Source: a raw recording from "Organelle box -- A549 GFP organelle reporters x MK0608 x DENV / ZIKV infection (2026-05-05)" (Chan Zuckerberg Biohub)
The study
Live A549 human lung adenocarcinoma cells carrying one GFP organelle marker and one mCherry virus reporter are imaged with or without dengue or Zika virus, in the antiviral MK-0608 or its solvent DMSO.

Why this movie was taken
It is one of 16 fields of well F2, uninfected with DMSO, a control for the MK-0608 (F3) and Zika (F4) wells with the same marker. Nobody chose it for what it shows. Top left: GFP-TOMM20 (mitochondrial outer membrane), a maximum projection that may miss part of the cells' depth. Top right: label-free phase, one plane. Bottom left: mCherry pAL17, a Zika translocation sensor; from general knowledge, such sensors sit in the endoplasmic reticulum and move into the nucleus once the viral protease cuts them. Bottom right: merge, GFP green, mCherry magenta. Spinning-disk confocal, 0.353 µm per pixel. Four frames, at 0, 6, 12 and 18 h after the first; cells can move, divide or detach unseen between them. Contrast is fixed, with gamma 0.7; the brightest parts can saturate. Bleaching, drift and focus are uncorrected. Fields of one well may overlap.

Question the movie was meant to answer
Without virus or antiviral, how do the cells, their mitochondria and the distribution of the sensor look over 18 h, and does anything change?

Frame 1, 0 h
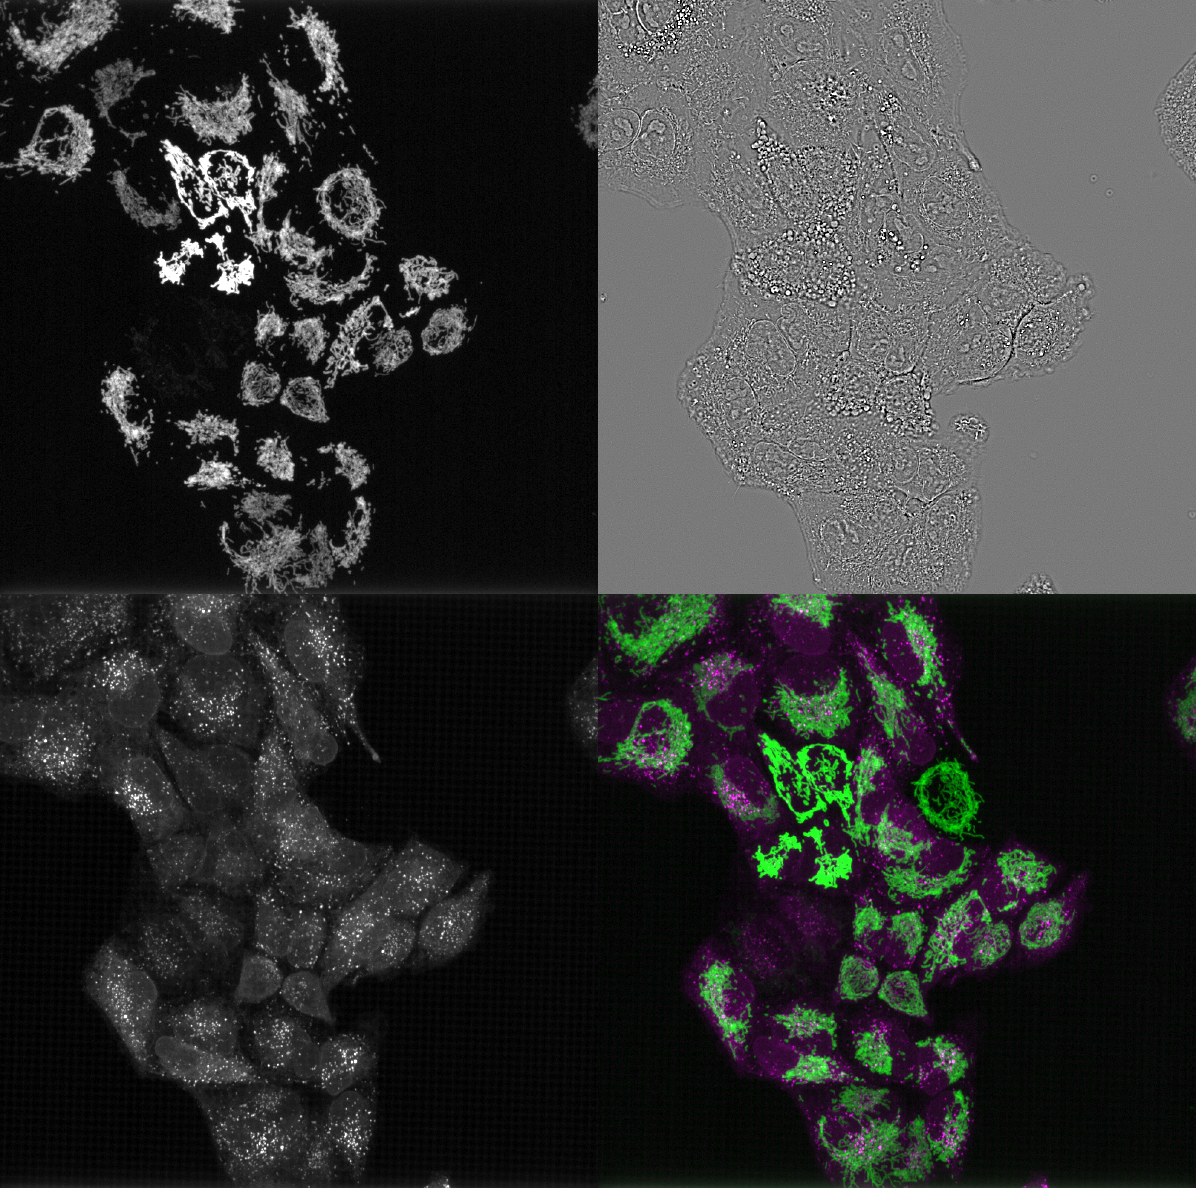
A549 cells are lung tumour epithelial cells that grow as cohesive, flat islands. Their mitochondria form networks that fuse, divide and travel along microtubules, and GFP-TOMM20 outlines them. The pAL17 sensor should stay tethered outside the nucleus until Zika protease cuts it. With no virus and only DMSO, this well tests how much mitochondria, sensor and cells vary on their own.

The island is attached and spread, with open substrate beside it. Most cells hold tubular mitochondria gathered around or beside the nucleus, as expected of healthy cells. TOMM20 level varies greatly: four neighbouring cells are far brighter, the lower two with thick, clumped mitochondria and the upper two with mitochondria ringing the nucleus, while two cells next to them are almost unlabelled. Strong overexpression could itself cause clumping, though saturation also thickens them. The bright cells are packed with refractile granules in phase, perhaps lipid droplets or lamellar bodies, which A549 cells can make (PMC5085087). A small pair with ordinary TOMM20 is just as granular, so the granules need not come from TOMM20 overexpression.

The sensor appears as a diffuse haze with bright puncta, probably lysosomes, where mCherry keeps its fluorescence (PMC3931630). A thin rim around many nuclei fits sensor in the nuclear envelope, which is continuous with the endoplasmic reticulum. Haze over the nuclei is about as bright as beside them, so some signal there exists without virus, from membrane above and below or from freed mCherry. One cell with a ring of mitochondria lacks detectable sensor. The small granular pair could be recent daughters, but no division has been seen.

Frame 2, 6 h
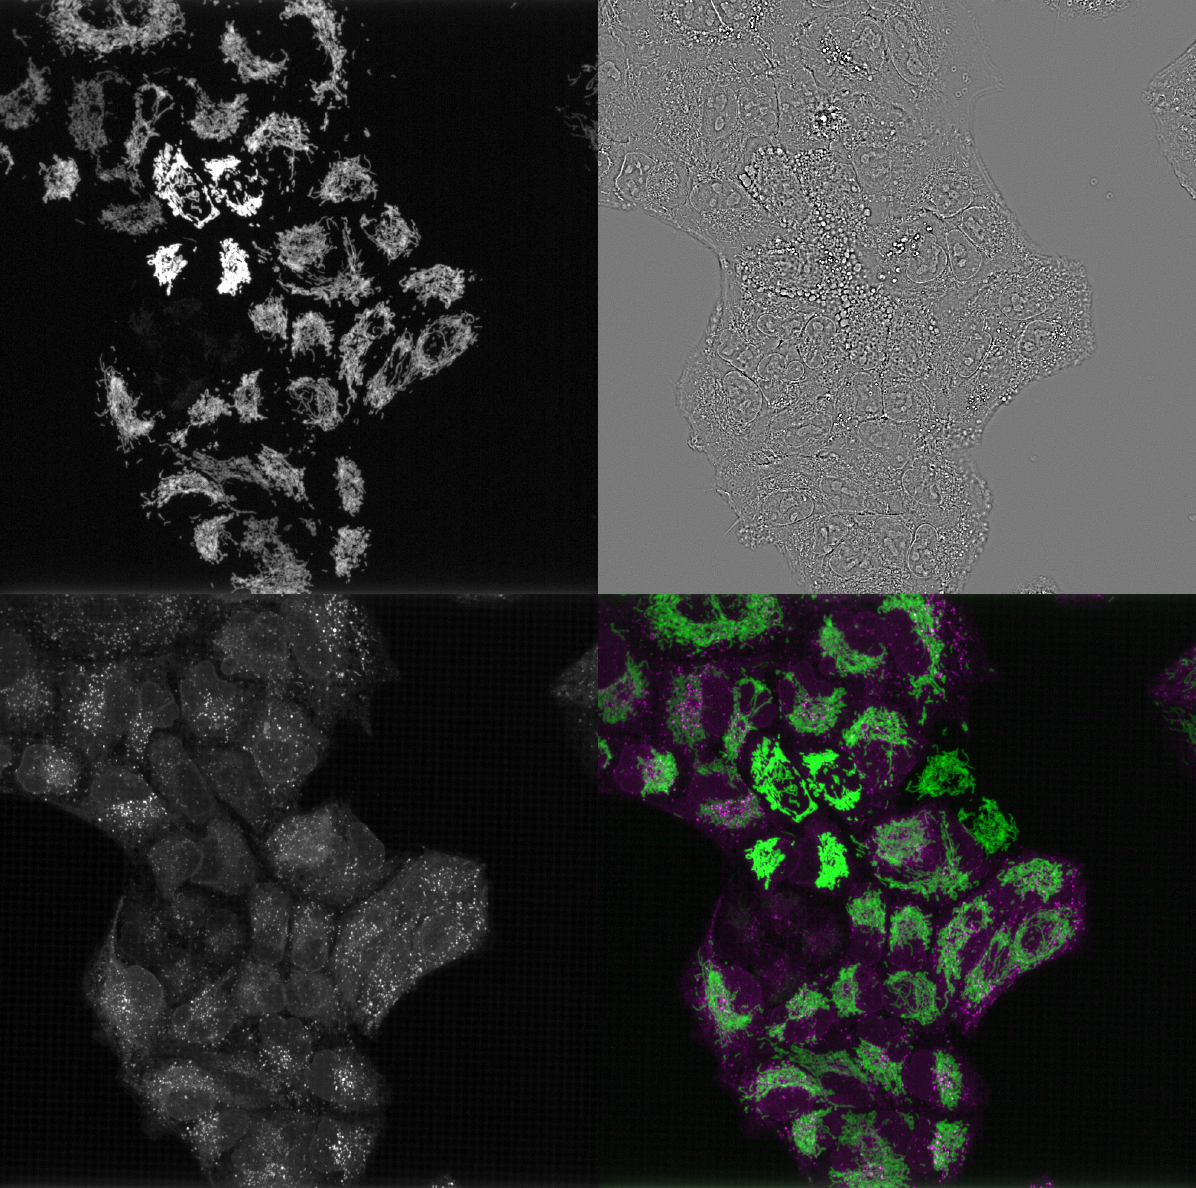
The island keeps growing and rearranging, as uninfected cells should, and cell number rises through at least three probable divisions. Where the single sensor-negative cell sat, two smaller cells now lie side by side, both with TOMM20 networks and no detectable sensor. In the almost unlabelled patch, two cells have become four: four nuclei now face one another, each with its own faint network. Shared, unusual expression makes both groups likely daughters, though mitosis fell between frames. The small pair noted earlier has joined the sheet and lost its dense granules, but its networks are no wider yet.

Along the open margin, cells have flattened and closed the gaps seen in phase between them, probably by crawling and re-forming junctions.

The four very bright TOMM20 cells survive. The upper pair still wraps its nuclei with partly separate threads, the lower pair stays clumped, and granules persist around the group. Elsewhere, networks change shape but stay tubular.

The sensor shows no general shift: haze still lies over many nuclei, so faint nuclear signal alone cannot report Zika protease here. Bright puncta are about a quarter less dense while the haze hardly changes, so the punctate pool, probably lysosomal, is falling, becoming diluted or harder to detect.

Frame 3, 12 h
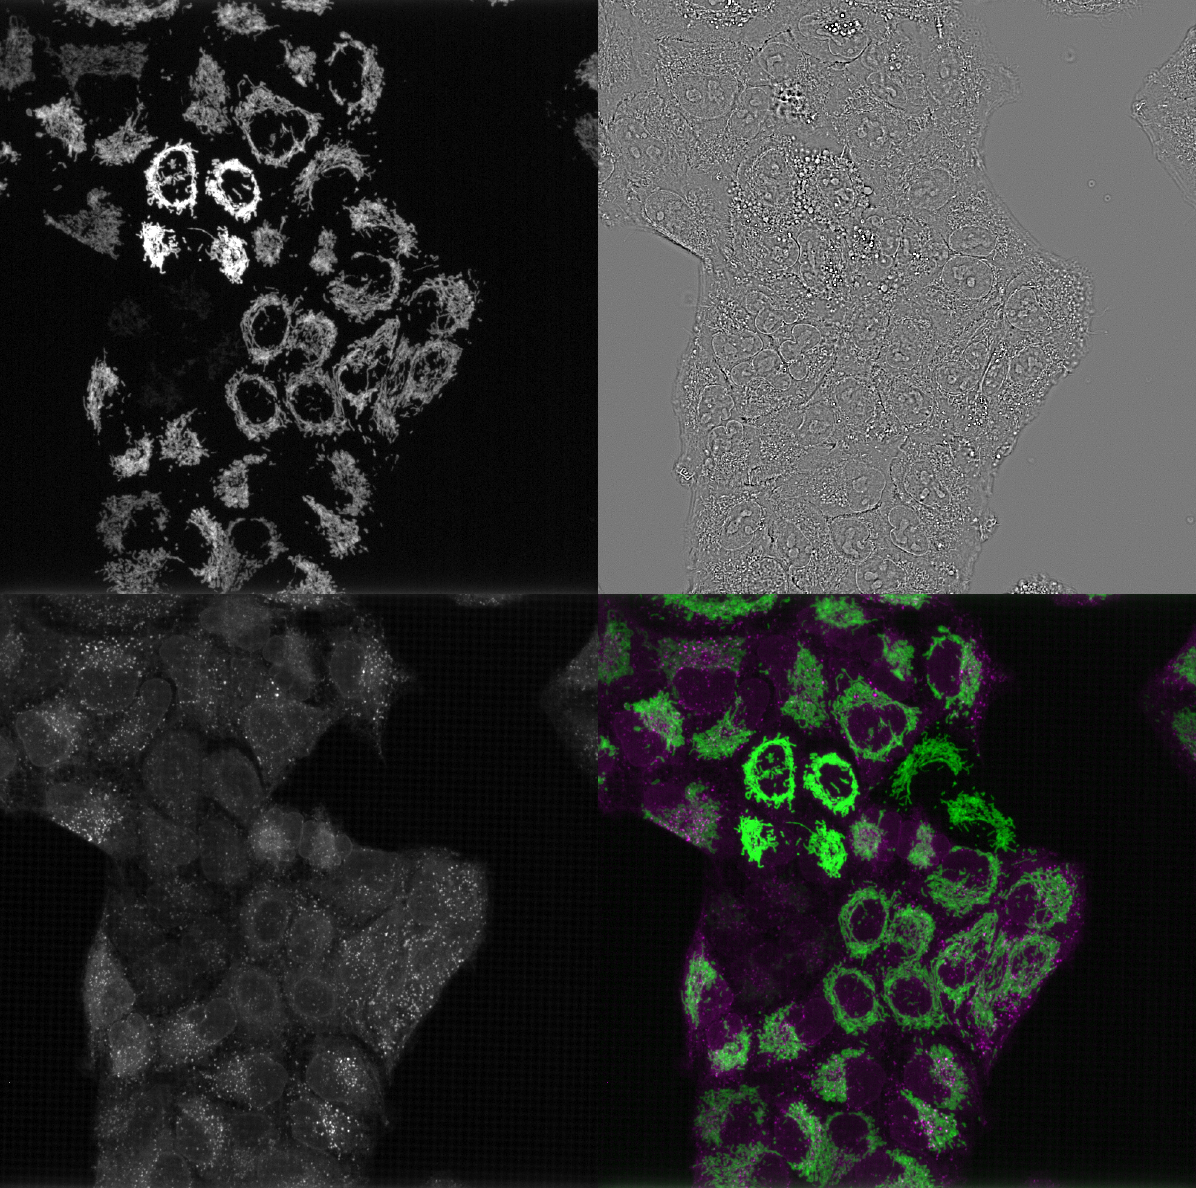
The uninfected island keeps proliferating and spreading. Another division is likely: the compact sensor-bright cell beside the very bright TOMM20 group has been replaced by two small, sensor-bright cells with compact mitochondria and lobed nuclei, though mitosis was not captured. Their nuclear lobes are outlined by sensor and dimmer than the bright cytoplasm beside them, so this is not translocation. The sensor-negative pair remains negative and the faint group of four remains faint, supporting stable, inherited differences in expression. Cells along the open margin have filled a notch, probably by crawling outward.

Several central cells now show mitochondria as rings around the nucleus instead of caps or meshes, including both members of the small pair seen at 0 h, whose networks have widened. The upper two very bright cells, already ringed, now have rounder, denser rings. Microtubule-based redistribution or cell flattening could do this, but a projection missing mitochondria above the nucleus could look similar. Networks remain tubular, and granules near the bright group are fewer, so these cells are not visibly deteriorating.

The sensor again shows no general move into nuclei. Its bright puncta keep thinning out while the haze changes little.

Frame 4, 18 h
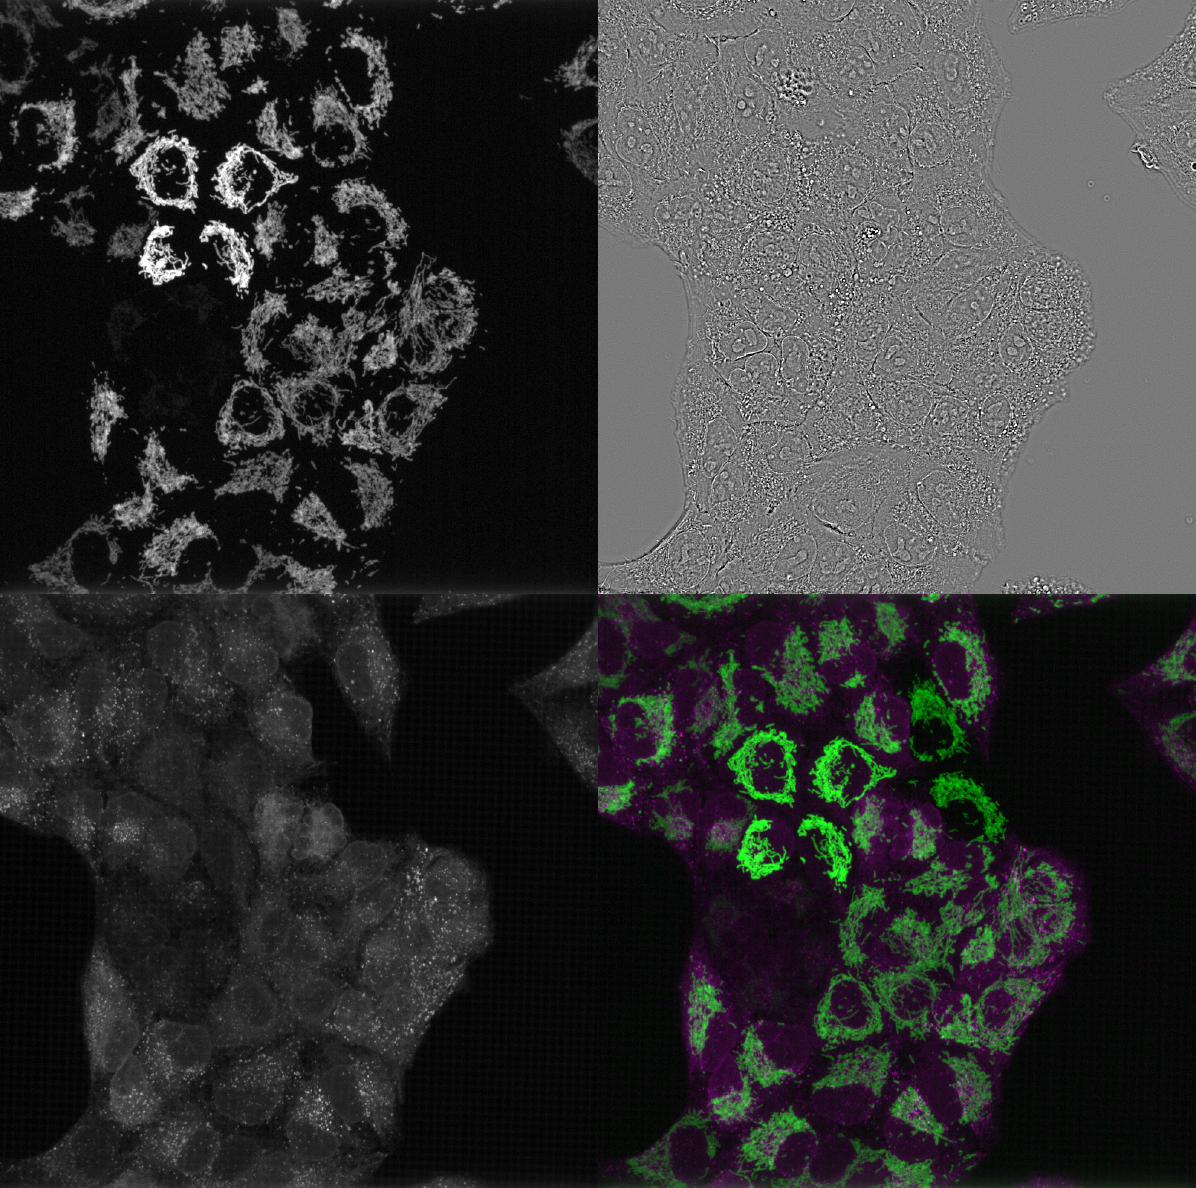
The uninfected sheet keeps spreading and rearranging without visible collapse or cell loss. On one flank, cells have extended over bare substrate, and the neighbouring island reaches closer, consistent with lamellipodial crawling.

Some central cells have turned their mitochondrial rings into crescents or one-sided mats, but the small pair from 0 h and the upper two very bright cells keep theirs. Ring arrangement is therefore reversible in some cells and persistent in others, probably reflecting transport along microtubules as cells move and change shape. Among the cells at the open margin, one holds long, roughly parallel tubules, as an elongated neighbour there did earlier. Two compact networks among them could belong to new daughters, but identities cannot be followed with confidence across six hours.

The four very bright TOMM20 cells have widened their networks, the lower two opening into C shapes, and their densest granules have dispersed. Threads look clearer partly because less of the signal is saturated. This weakens the earlier suggestion of stress. The sensor-negative pair and the sensor-bright pair keep their expression, as related cells would.

The sensor again shows no general nuclear shift, despite haze in many nuclei, but its bright puncta have fallen to well under half their 0 h density with little change in haze. Across 18 h, this control varies through movement, probable divisions, mitochondrial repositioning and loss of detectable sensor puncta.

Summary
A549 cells form a cohesive epithelial sheet that grows by division and by crawling onto bare substrate, covering about 54% of the field at 0 h and 69% at 18 h, while their mitochondria are continually reshaped and repositioned. At 0 h most cells hold tubular TOMM20 networks beside or around the nucleus, and pAL17 appears as haze, a rim around many nuclei and bright puncta, probably lysosomes. By 6 h two likely daughters replace the one sensor-negative cell, two nearly unlabelled cells have become four, and cells along the margin have closed gaps. By 12 h a sensor-bright cell has probably divided, and several central cells have gained mitochondrial rings around the nucleus. By 18 h some of those rings have probably opened into crescents or mats while others persist, and the sheet has spread further. The four very bright TOMM20 cells persist, and the dense granules around them thin out. A small rounded body at the margin at 0 h is gone by 6 h. It carries no evident TOMM20 and may be debris, but isolated cell loss cannot be excluded.

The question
This movie answers it partly. All four frames show attached cells with mostly tubular mitochondria and no general move of the sensor into nuclei. In hand-picked nuclei, haze over the nucleus is about equal to that beside it (median ratio 1.1 at 0 h, 0.9 at 18 h). In one Zika-infected field of the same experiment, the same measure reaches about 4 at 18 h, so translocation on that scale would have been recognised. Faint nuclear haze alone does not mean viral cleavage. What changes is sheet area, cell number in places (6 and 12 h), mitochondrial arrangement (12 and 18 h) and sensor puncta, whose density above a fixed brightness falls by about 60% while haze hardly changes. Two other fields of this well lose only about a fifth, so bleaching common to the well does not readily explain the whole fall. Local focus, cell flattening or real lysosomal turnover remain possible. Six-hour gaps hide mitosis and prevent reliable tracking, and one field cannot establish the normal rates for the well. Drug and virus effects need several fields of wells F3 and F4.

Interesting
1. Several neighbouring cells gain mitochondrial rings together at 12 h, including both members of a probable daughter pair from 0 h. A shared change in cell shape or crowding, or a similar time since division, could reposition mitochondria along microtubules. Confidence is low, because the projection may miss mitochondria above the nucleus. Full-depth stacks every few minutes, with a microtubule label and brief nocodazole, would test this.

2. The four brightest TOMM20 cells start among dense granules, the lower two with clumped mitochondria, then show wider or clearer networks as the granules thin. They may be related cells. A small pair with ordinary TOMM20 loses equally dense granules by 6 h, so granules may track cell thickness, spreading or lipid stores more than overexpression. Falling saturation explains part of the clearer threads. Unsaturated imaging, lipid and lysosome dyes and sorting by GFP level would help.

3. Compact probable daughters carry bright sensor haze: about 1.4 times the sheet's typical level in the 0 h pair, and 2.5 to 3 times in the 12 h pair, whose lobed nuclei stay dimmer than the cytoplasm. Thick cells, or sensor redistributed at mitosis, could still mimic weak translocation in a virus assay, so nuclear brightness should be compared with cytoplasm in the same cell. Confidence is moderate that they look this way and low on the mechanism. A nuclear marker, a cleavage-resistant sensor and imaging through mitosis would separate these explanations.

